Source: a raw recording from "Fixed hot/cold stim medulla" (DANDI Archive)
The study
Live larval zebrafish were imaged by two-photon microscopy while the water flowing past them was warmed and cooled, to ask how neurons of the medulla (hindbrain) represent hot and cold stimuli.

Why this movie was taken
It is one of many optical planes recorded one after another, each during its own run of a similar temperature sequence. This is plane index 13 of fish 92 (5 days post fertilisation, nac -/-; Elavl3-H2B:GCaMP6s), aimed at the medulla; neighbouring regions may be included. The indicator sits in neuronal nuclei: each small spot is a nucleus, brighter when its neuron is active. One grey panel, 0.893 µm per pixel (about 400 µm across), 0-1068 s, 171 frames, each a 6.3 s average of 15 raw frames, so faster changes are blurred. Approximate temperatures: 24.5 °C at start; cooling to 18.6 (27-77 s); stepped warming to 32.3 by 220 s; near 31.5 to 309 s; cooling to 17.9 by 414 s; near 18 to 497 s; 24.5-24.9 (540-627 s); near 31.3 (659-739 s); cooling to 25.4 by 805 s; near 18 (924-968 s); 28 at 1007 s; 24.6 at 1051 s; 29 at end. Smoothed, fixed contrast, no motion or bleaching correction; fine speckle is photon noise, focus may drift, and the picture may be rotated or mirrored.

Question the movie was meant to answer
Does nuclear calcium fluorescence in this plane change with water temperature and, if so, in which spots and when?

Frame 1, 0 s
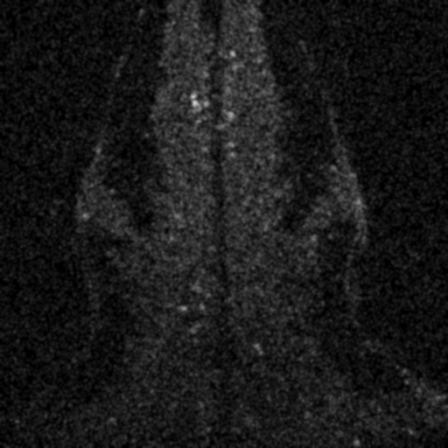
The larval hindbrain lies on both sides of a dark midline, its two columns of neurons each carrying GCaMP6s in the nucleus. The tissue is narrow at one end and broadens toward the other. In a more dorsal plane of this fish the cerebellar arc and optic tectum lie at the broad end, so the narrow end is the caudal medulla and the broadest tissue may already be rostral hindbrain or midbrain. The fainter lateral wedges and thin borders could be neighbouring neural tissue, ganglia or skin, and I cannot tell which.

When a neuron fires, calcium enters through voltage-gated channels and spreads into the nucleus, where it brightens the indicator. Nuclear signals rise and decay over seconds (nuclear GCaMP3 was about half as fast as the ordinary form in PMC4244806), so they report sustained activity better than single spikes. In other work on larval zebrafish, trigeminal and other somatosensory neurons carry temperature information into the hindbrain, where circuits transform it and influence swimming. Warming and cooling the water will test which neurons follow heat, cold or their rate of change.

At about 24.5 °C, before the first cooling, most nuclei are dim. A small cluster beside the midline in the narrower part is brightest, with a few spots across the midline and others scattered in the broader part. These neurons may be spontaneously active, or simply express more indicator; one frame cannot separate the two, and no thermal response can yet be assigned.

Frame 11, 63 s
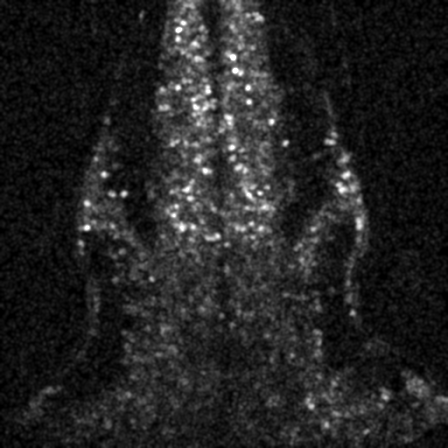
Falling water temperature is now accompanied by a broad, bilateral recruitment of hindbrain neurons. Through the first 20 s or so of cooling, only a modest number of nuclei brighten. Then, between 50 and 63 s, many light up in both columns of the narrower part and in the lateral wedges, while the broader part rises much less. That selectivity argues against a simple effect of cold on the indicator's brightness, and sustained firing is probably loading these nuclei with calcium.

The delay could mean that the neurons respond at a cold threshold, or integrate the cooling over time. A swim or struggle, arousal, or a focus shift could also contribute, so repeated cooling must test the link. Two nuclei beside the midline were already bright by 19 s, before cooling, so their activity did not begin with cold.

Discrete bright nuclei in the wedges now favour neural tissue there, possibly cranial ganglia, over skin alone.

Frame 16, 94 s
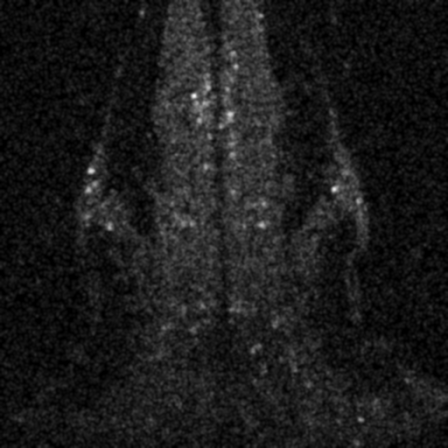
The cold-associated activity peaks near the end of cooling, then collapses as the water begins to rewarm. Up to 75 s the narrower columns stay strongly active, and nuclei of the broader part and its lateral edges now join in. Between 82 and 94 s most nuclei go dark, though the columns' diffuse fluorescence persists. The likely cause is that cold drive falls, firing stops, and pumps and exchangers clear the calcium over seconds.

The timing favours neurons driven by cold or by falling temperature, but one cycle cannot separate these from the end of a movement or arousal bout. A cluster beside the midline outlasts the rest. Some of its nuclei were bright before cooling, so they are probably tonically active.

The broader part's later rise weakens my earlier selectivity argument. The thin borders also brighten and fade, and different wedge nuclei stand out at 94 s, so a focus shift may contribute; those nuclei are not yet assignable to warming.

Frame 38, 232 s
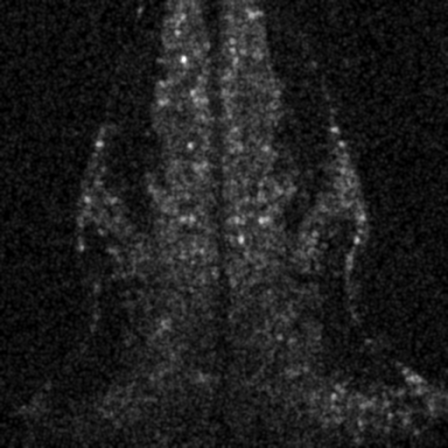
Hindbrain neurons are recruited broadly a second time, now at the hot end of the cycle, first as a brief burst and then as a slower build-up. Through most of the stepped warming activity stays sparse: from 163 to 207 s a weakening midline cluster persists with a few isolated nuclei. At 214 s, with the water near 31 °C, many nuclei light up within one 6 s frame, most densely in one column; by 226 s most have dimmed. By 232 s both columns, the wedges and the tissue beside the broad end are rising again in steady heat. The late onset suggests a heat threshold or slow integration more than a graded response to warming, but so brief a burst fits arousal or swimming at least as well.

Paired nuclei on both sides of the midline, level with the wedges, glow at 94 s and again now. They may follow both extremes or a shared behavioural state.

Wedge nuclei bright at 94 s fade by 119 s, return by 138 s and fade again, so they do not simply track temperature. Different wedge and border nuclei stand out now. The tissue has slid about 3 µm toward the narrow end since 138 s, as the water warmed, so a change of plane probably contributes.

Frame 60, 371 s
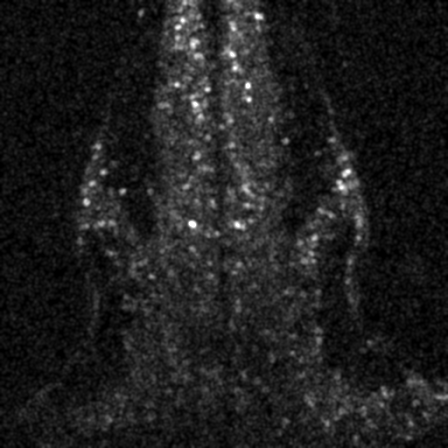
The hindbrain now mounts a second cold-direction response. Before it, the heat-associated activity builds to a maximum at 270 s, then drops by 276 s and stays only partly raised to 308 s, although the water remains near 31.5 °C. Those neurons adapt to steady heat, or a movement or arousal bout ended.

As cooling starts, nuclei at the narrow end brighten from about 327 to 352 s, while the water is still warm. Then, between 346 and 371 s, more light up along both sides of the midline and in both wedges, while the broader part rises less. If cooling is roughly linear, the water is only near 23-24 °C by 371 s, close to the starting temperature at which most nuclei were dim. That weakens my fixed cold-threshold idea and favours a response to falling temperature, or to cold relative to the recent warmth. Behaviour remains possible.

The paired nuclei flanking the midline stay bright through most of the hot plateau and brighten further into cooling, so heat alone does not explain them. The tissue slides about 3 µm back toward the broad end between 308 and 371 s as the water cools, so a change of plane may add to the apparent recruitment.

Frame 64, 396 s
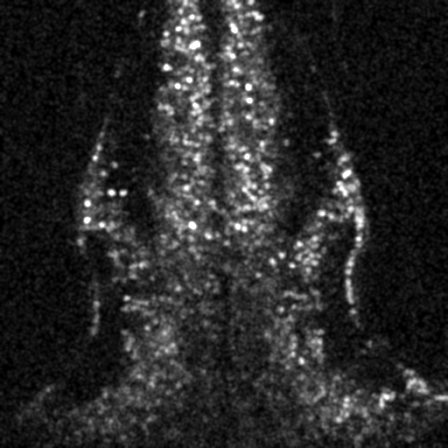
The hindbrain's cold-direction response now grows in a second, much larger wave. Through 383 s the columns change little, then between 383 and 396 s, most steeply in the last 6 s, nuclei brighten densely in both columns and spread toward the broader part. If cooling is roughly linear, the water passes from about 22 to 20 °C, nearly the range that accompanied the first broad recruitment at 50-63 s. I dismissed a cold threshold too readily: the first wave may follow falling or relative cold, while this larger population probably engages near 20-22 °C, although integration over time or a movement bout could look similar.

In one wedge, two adjacent nuclei brighten by 383 s, before the columns surge. The nuclei flanking the midline stay bright and in place, arguing against a large focus shift there. The borders and broad part began changing earlier, from 377-383 s, so drift may inflate their rise.

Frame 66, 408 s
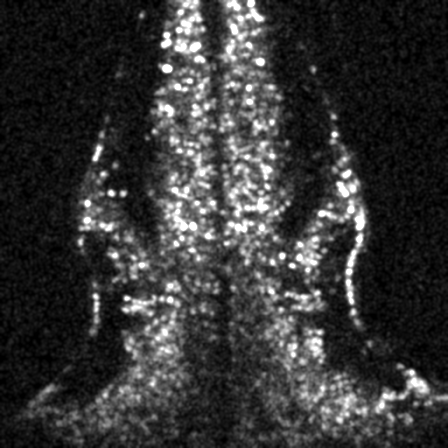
The second cold response now spreads through most of the hindbrain plane, as the water nears its coldest, about 19 °C if cooling is linear. Between 396 and 402 s the columns gain little, apart from one lateral nucleus that brightens strongly, while the broader part's flanks, which have been climbing since about 383 s, brighten by more than a quarter. By 408 s dense sets of nuclei light up in both columns, and the paired transverse rows and flanks of the broader part brighten on both sides.

The columns reach half of their response about 3 s before the flanks here and about 5 s before them in the first cooling. Both lags are shorter than one frame, so the order is only suggestive, but the two responses came at similar temperatures. This repeat strengthens the link to cold. The broader part's neurons may need slightly deeper cold, receive drive relayed from the columns, or rise almost together with them; a movement bout remains possible.

Nuclei near the broader part's midline stay dim, so uniform cold brightening of the indicator cannot explain everything. The borders brighten too, so focus drift probably still contributes.

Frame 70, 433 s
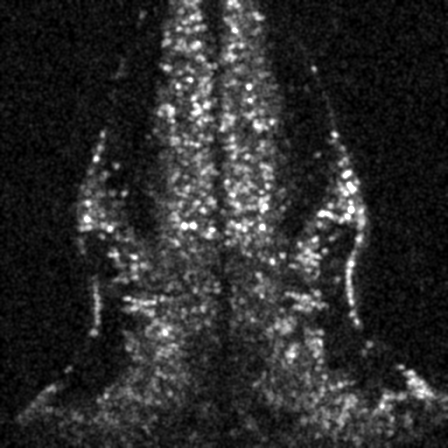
Much of the hindbrain's cold response is now decaying although the water stays near 18 °C. The columns are brightest at 408 s and already ease by 415 s, as cooling ends; the broader part peaks at 415 s, about one frame later. Both then fade together, and by 433 s each has lost roughly two-fifths of its rise, with the lateral nucleus that had flared strongly also dimmer. The fall is gradual and incomplete.

Since the cold has not lifted, a fixed threshold with sustained firing cannot explain these neurons. They probably respond to falling temperature or adapt to steady cold, with slow nuclear calcium clearance drawing out the decline; the end of a movement bout remains possible. This also qualifies my 94 s reading: that collapse need not have required rewarming.

The nuclei flanking the midline, level with the wedges, stay bright and in place, so their drive is more persistent, and a large sideways shift is unlikely there. The early wedge pair, bright to about 427 s, is dimmer by 433 s but still visible.

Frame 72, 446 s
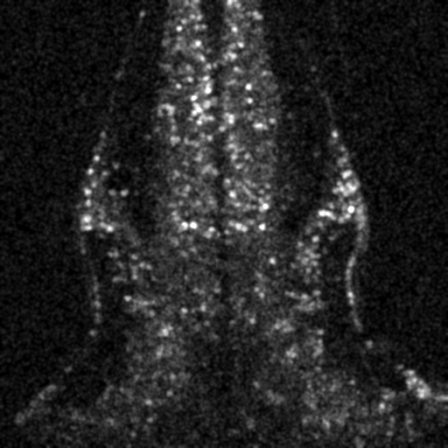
The hindbrain's cold response keeps decaying while the water stays near 18 °C, which adds to the case for adaptation or sensitivity to falling temperature. From 433 to 440 s, dimming is gradual and widespread, with most nuclei in the two columns and the broader part's flanks fading in place, as expected if firing has dropped and pumps are slowly clearing nuclear calcium.

What remains is a smaller, more persistent set. The row flanking the midline, level with the wedges, is still bright, and so is a cluster beside the midline in one narrow column. That cluster appears to be the one that outlasted the first cold response, so tonic drive is more likely than cold coding. Several wedge nuclei also persist and may adapt slowly.

Between 440 and 446 s, one border becomes more continuous, its wedge shows different nuclei, and a few spots emerge in the broader part. A slight focus shift or tilt probably exaggerates some of this later loss, although the midline row stays in place.

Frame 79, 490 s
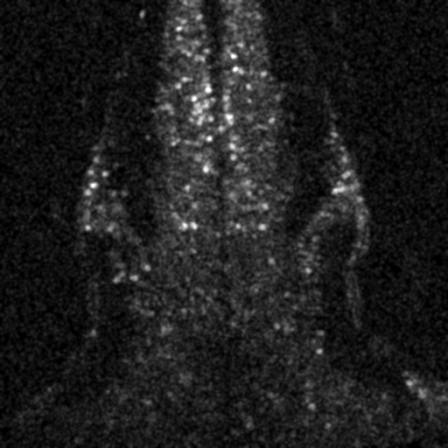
The hindbrain's cold response has run down to a sparse set of active neurons while the water stays near 18 °C, but the decline is not smooth. The broader part fades from 446 to 465 s and stays dim. The narrow columns also dim by 465 s, partly re-brighten at 477-484 s, then fall again by 490 s. With little change in temperature, that rebound probably reflects recurrent network activity, a movement or arousal bout, or a brief focus change, so adaptation alone is too simple.

Membership also shifts. A pair of nuclei in one column fades by 465 s, while two others nearer the narrow end stand out then and persist. These could be late or sustained cold responders, but this interval cannot show that.

The cluster beside the midline and the outer members of the row level with the wedges persist, consistent with tonic drive. The borders fade or change form, and the wedges show different nuclei, so slow focus drift probably exaggerates the loss in the broader part.

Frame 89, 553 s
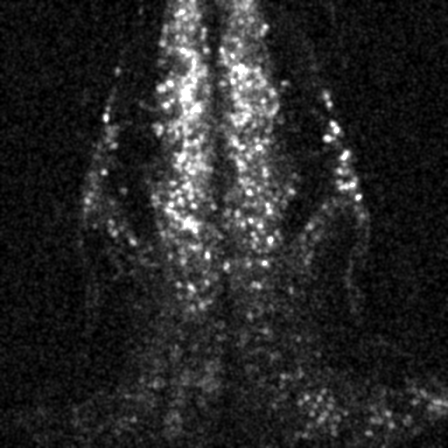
Most of the hindbrain's residual cold activity switches off with rewarming, then the network fires massively at a neutral temperature. After a brief rise at 503 s, the columns dim by 509 s and are nearly dark from 521 to 534 s, as the water warms toward 24.5 °C. So part of the persistent activity did depend on cold. The row flanking the midline vanishes too, which corrects my tonic reading. Having been active in both heat and cold, it may signal departure from neutral. Only part of the midline cluster and one nucleus across from it stay active, fitting tonic drive.

At 540 s, just as rewarming ends, nuclei begin to brighten in one column; by 547 s that column is densely active and ahead of the other, and by 553 s both are full. A struggle, swim or arousal bout is the likeliest cause, though a delayed response to rewarming is possible. Different nuclei appear in the wedges and beside the broad end, and the row does not clearly return. The tissue slid about 2 µm back toward the narrow end during rewarming, so the plane probably differs from that of the cold hold. This surge makes behaviour a more serious alternative for the earlier broad responses.

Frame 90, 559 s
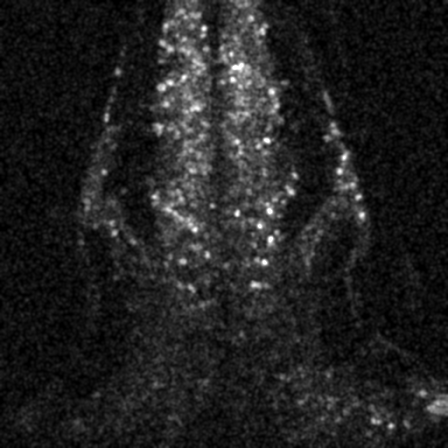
The neutral-temperature surge is already ending: within about 6 s both columns lose roughly half of their extra fluorescence while the water stays near 24.5 °C, although most of the recruited nuclei are still brighter than at rest. Firing has probably stopped in many of these neurons, and calcium is being cleared from their nuclei. Such a short episode fits a struggle, swim or arousal bout better than sustained coding of rewarming, though tail movement is not visible here. By contrast, the second cold response ran down over tens of seconds, so a single brief bout would not easily explain it.

The loss is selective. Several nuclei flanking the midline and near the columns' broader ends stay bright, and two on one column's lateral edge, level with the wedge, brighten further. These neurons may fire longer or be recruited later.

Many nuclei remain in place, but one border changes from spots to a streak and its wedge nuclei fade, so a small focus shift may steepen the decline.

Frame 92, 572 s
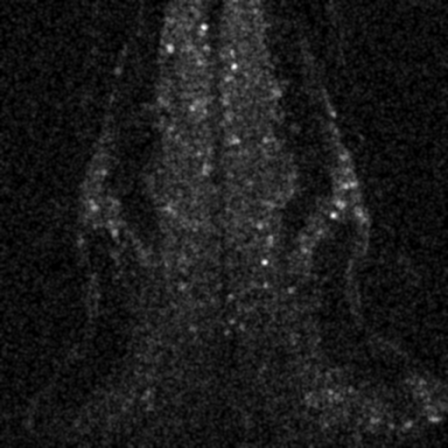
Most hindbrain neurons recruited by the surge fall silent, and the network returns to a sparse resting state while the water stays near 24.5 °C. The remaining half of the surge is lost between 559 and 565 s: both columns, the oblique row in one of them and the two late-brightening lateral nuclei dim to diffuse fluorescence, then change little by 572 s. The whole episode lasts about 25 s, roughly two frames up and two frames down, with no matching temperature change, so a movement or arousal bout remains likeliest, with calcium clearance following.

A few nuclei near the midline at the narrow end, and one toward the columns' broader end, remain bright in place, so tonic firing or high indicator expression is likely and a large focus shift unlikely.

By 572 s, different wedge nuclei stand out, one strongly. They could be spontaneously active ganglion neurons, but the borders also change, so a small local focus shift could explain them and steepen the decline.

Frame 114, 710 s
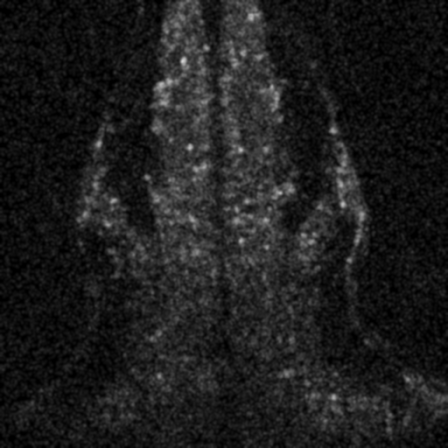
Heat now recruits hindbrain neurons a second time, but in brief, separate episodes. After a one-frame rise at neutral temperature at 616 s, mostly in one column and the wedges, the network is dim at 641 s, although warming is under way. From 653 to 678 s, with the water reaching 31.3 °C, the columns are about as dim as at any time so far; a few nuclei brighten, including pairs flanking the midline about 15-25 µm nearer the broad end than the earlier row. At 685 s many nuclei light up in both columns and are dim again by 691 s; a weaker episode follows at 710 s.

Silence during the ramp argues against a simple warming-rate response. A heat threshold or slow integration remains possible, but pulses this short in steady heat fit arousal or movement bouts well. The original row reappears from 691 s and stays, which supports departure from neutral for those few neurons. One column nucleus is lit from 653 s in most frames, as it was through much of the first hot plateau, making it the best candidate heat neuron.

By 710 s, lateral column clusters stand out. The nuclei I called tonic at the narrow end dim by 641 s, one recovering in part by 691 s. Heat may suppress them, but the tissue slides about 4 µm toward the narrow end between 616 and 666 s, so a change of plane may also dim them.

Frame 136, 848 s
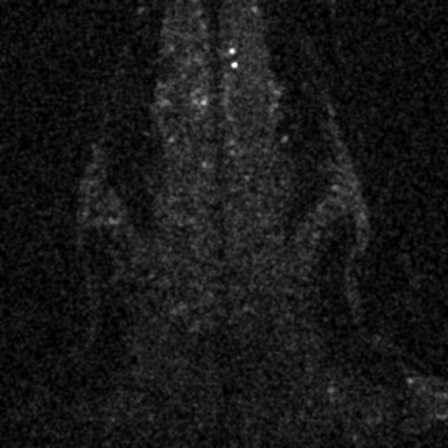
Cooling from the hot plateau recruits a selective set of hindbrain neurons, which fall quiet once the water is back near 25 °C. The 710 s heat-associated activity has faded from most of the columns by about 722 s, before cooling begins, while the narrow end and the lateral clusters stay raised. By 754 s the pair flanking the midline is bright. Activity is greatest at 779-785 s, when the lateral clusters flare once more. By 804 s a short file in one column and many nuclei in both wedges are bright, and most dim from 823 s.

The water is still well above 20-22 °C, so these neurons probably sense falling temperature or cold relative to recent warmth. Such responses fit wedges holding sensory ganglion neurons, which remains unproven. The dense column surge is absent, consistent with that population needing deeper cold.

The pair is brightest during cooling and gone by 848 s, so my departure-from-neutral idea may partly reflect sensitivity to change. Two nuclei at the narrow end brighten or stay bright, arguing against wholesale focus loss. One of them had largely recovered before cooling began, so suppression by steady heat is not secure.

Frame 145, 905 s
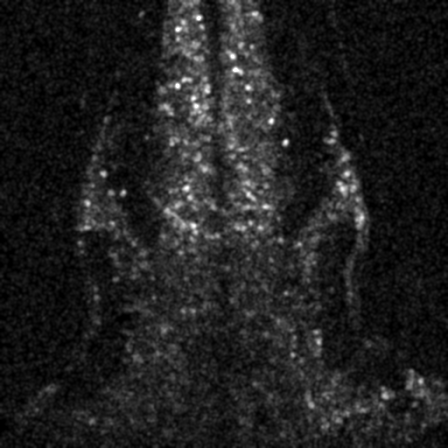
The hindbrain's dense cold-associated response returns in the third cycle, after a sparse lead-in. Through 867 s activity stays confined mainly to the two narrow-end nuclei and a small cluster across the midline. A lone nucleus just outside one column, faint until then, brightens strongly from 873-880 s, peaks at 892 s and is still bright at 905 s. The same nucleus lit during both earlier deep coolings and was dark in the heat, making it a strong candidate for an early cooling responder. At 886 s more nuclei join, mostly in one column and both wedges; the wedges partly fade by 892 s. By 905 s both columns, the wedges and transverse rows level with them are densely active, while much of the broader part is still dimmer.

The exact temperature is uncertain, but the water is approaching 18 °C. The surge was absent during cooling to about 25 °C, so a deeper-cold requirement gains support over falling temperature alone.

The narrow-end nuclei have shifted 4-5 µm toward the broad end since 848 s, slightly more than the lateral nucleus, so the tissue has deformed a little. The shift is smooth and keeps pace with the cooling, so thermal drift of the preparation is likelier than a swim or struggle; it may alter which nuclei are visible.

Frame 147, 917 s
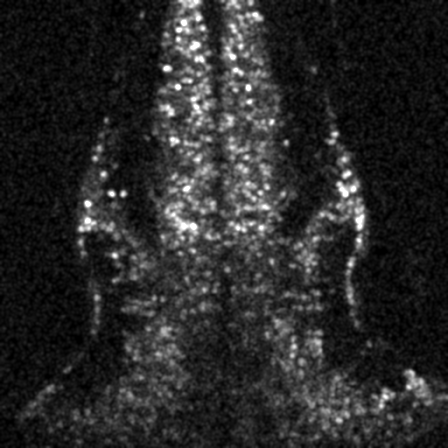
The hindbrain's third cold response now spreads through the columns and the broader part, as the water nears 18 °C. By 911 s both columns and wedges strengthen modestly, and the broader part's flanks, climbing since about 898-905 s, brighten clearly. By 917 s nuclei brighten steeply throughout both columns, especially at the narrow end, and the broader part's flanks and paired transverse rows follow on both sides, while its midline stays dim.

A dense response late in cooling has now appeared in all three cycles, so chance movement bouts alone are an unlikely explanation. In each the flanks reach half of their response only about 3-5 s after the columns, which is less than one frame. A higher firing threshold or drive relayed from the columns could explain such a lag if it is real.

The lone lateral nucleus fades as its neighbours surge, so my early cold candidate probably responds transiently or adapts, unless it is leaving focus. A wedge pair brightens strongly; if it is the early pair from the second cooling, its timing varies. Many column nuclei stay in place, arguing against a large shift, but the brighter, more continuous borders suggest some focus change.

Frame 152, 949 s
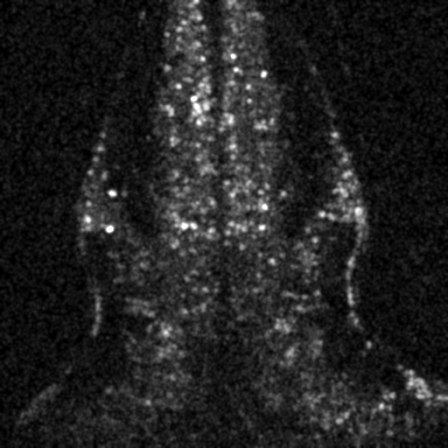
The hindbrain's third cold response peaks as cooling ends, then runs down while the water stays near 18 °C. Both columns remain densely active to 924 s and the broader part's flanks to about 930 s; from 930 to 949 s most nuclei dim gradually. As in the second cycle, this supports adaptation or sensitivity to falling temperature, with slow calcium clearance, and again the columns begin to fade about one frame before the broader part.

Individual neurons follow different courses. A lateral column nucleus flares by 917-930 s and fades from 942 s; it is the one that flared in the second cooling. In the bright wedge pair, one nucleus fades by 936 s while its partner persists and a third, nearby, switches on. The early cooling nucleus outside one column is nearly off by 942 s, while another nucleus outside the same column, about 44 µm nearer the broad end, has been lit since 917-924 s.

The nuclei flanking the midline level with the wedges again persist, as does a midline cluster that brightens as its neighbours dim, so these may be sustained cold responders. One border stays bright, so wholesale focus loss is unlikely.

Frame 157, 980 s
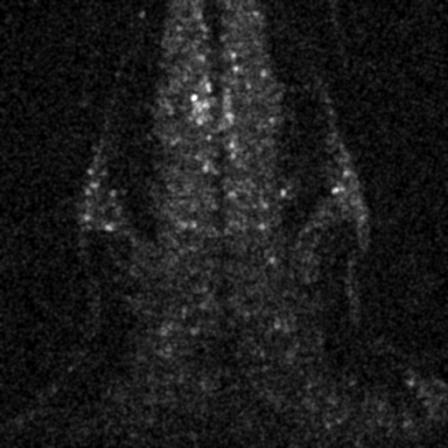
The hindbrain's cold-associated activity rebounds in steady cold, then collapses as rewarming begins. The columns brighten again at 955 s and strengthen to 961 s, most densely at the narrow end, while the broader part keeps fading, so the run-down I described at 949 s was only partial. A weaker rebound occurred late in the second cold hold. Recurrent network activity or a movement bout could drive both, and simple adaptation cannot.

Both columns remain active at 967 s, dim steeply by 974 s and are mostly diffuse by 980 s. The water is still only about 19 °C, so rising temperature probably withdraws or inhibits the drive before the cold has lifted, although the end of a bout could coincide.

The row level with the wedges fades too, so its persistence looks partly cold-dependent. Part of the midline cluster survives, which fits more tonic drive. The nucleus standing out just outside one column at 980 s is the one that switched on near the coldest point; it stays lit as the columns go dark. The early cooling candidate, about 44 µm nearer the narrow end, is off, as expected if it needs falling temperature. Fading borders suggest focus drift exaggerates some loss.

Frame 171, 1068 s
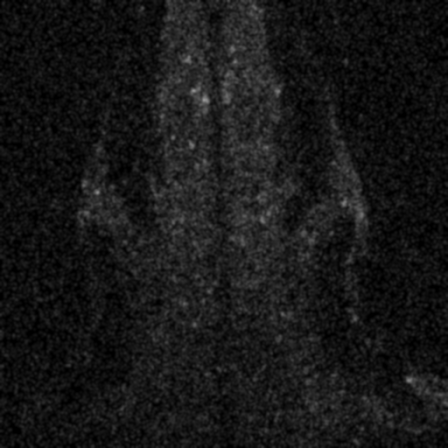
The hindbrain falls nearly silent on rewarming and mounts no broad response to the final mild swings (about 28, 24.6, then 29 °C). Both columns, including most of the midline cluster, dim by 993 s as the cold lifts. The dense populations stay quiet, which fits recruitment only by stronger cold or heat, though short exposure could also explain it.

Small sets still change. A few nuclei at the narrow end and lateral edge of one column brighten at 1024 s and weaken by 1037 s, making them weak candidates for warmth or its recent peak. The nucleus outside the other column that switched on near the coldest point stays lit to 1049 s and fades at 1055 s, so it outlasts the cold by more than a minute. The early cooling candidate on the same side is dark near 28 °C, brightens at 1043-1049 s as the water cools toward 24.6 °C, and is off again by 1055 s. Having lit in every cooling, it is the best single candidate for a cooling-sensitive neuron.

The midline cluster and a nucleus across from it are faint near 28 °C and partly recover near 24.6 °C, consistent with suppression by warmth. However, the tissue slides about 3-4 µm between these temperatures, and the borders and wedges change too, so focus shifts linked to temperature could mimic this.

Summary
Thermosensory input, known from other work to reach the larval hindbrain through trigeminal and other somatosensory pathways, appears here to engage large populations briefly rather than set a steady level of firing. Sustained firing loads neuronal nuclei with calcium, which GCaMP6s reports over seconds. At 0 s only a midline cluster and scattered nuclei are bright. Late in each deep cooling (57-75, 383-415 and 898-924 s), neurons fill both narrow columns and, almost together, the broader part. In the two long cold holds this activity runs down unevenly, with rebounds at 477-484 and 955-961 s, and it collapses on rewarming. Heat recruits fewer neurons: a burst at 214-220 s and a slower rise to 270 s in the first plateau, and brief pulses at 685 and 710 s in the second. Mild cooling to about 25 °C engages the wedges and part of the columns, and by 848 s the network is quiet again. A dense surge at 540-565 s occurs at neutral temperature. By 1068 s most neurons are silent.

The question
Yes for cold at the population level, and for some individual spots. Of the nuclei bright enough to follow, 146 of 190 in the columns, 70 of 87 in the wedges and borders and 161 of 217 in the broader part brightened in all three deep coolings, and column response strengths in the second and third agree (r about 0.8). The repeats make chance unlikely, and other planes of this fish also brighten in deep cold. The response fits a need for deep cold plus adaptation or sensitivity to falling temperature. The best single spot is a lone nucleus just outside one column that lights in every cooling (31-82, 364-427, 804-930 and 1043-1049 s) and is dark in the heat. Heat is weaker: 22 of 190 column nuclei are raised in both plateaus, and most of those respond to cold too. The row level with the wedges is active at both extremes; one column nucleus lit in most frames of both plateaus is a candidate heat neuron. The main limit is that the tissue slides up to about 5 µm along the body axis in step with temperature, so some spots may enter or leave the plane, and swimming was not recorded.

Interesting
1. Column neurons reach half of their cold response about 3-5 s before the broader part in all three deep coolings. The direction repeats, but the lag is shorter than one frame, so I am not sure of the order. It could reflect relayed drive or a higher threshold downstream. Faster imaging, slow cooling to different end points and silencing the columns would test this.

2. Column neurons surge at 540-565 s, starting on one side just as rewarming ends, while the broader part's flanks stay comparatively dim. The pattern of strongly active nuclei is nearly unrelated to that in cold (r about 0.1-0.2), although the plane had also shifted. Three other planes of this fish show no surge at this time, and one shows single-frame bursts at other times (113 and 999 s), so a struggle or arousal bout is likelier than a fixed rebound from cold. Tail recording, repeated rewarming and paralysis with motor nerve recording would test it.

3. Two narrow-end nuclei and part of the midline cluster are active at neutral temperature and in cold, and dim around steep warming (for example at 641 s and near 28 °C). One narrow-end nucleus recovers while the heat is still on. They may be tonic neurons inhibited by warming. My confidence is low because the dips coincide with the largest tissue shifts. A heat-insensitive nuclear marker, volumetric tracking and blocking inhibition would help.

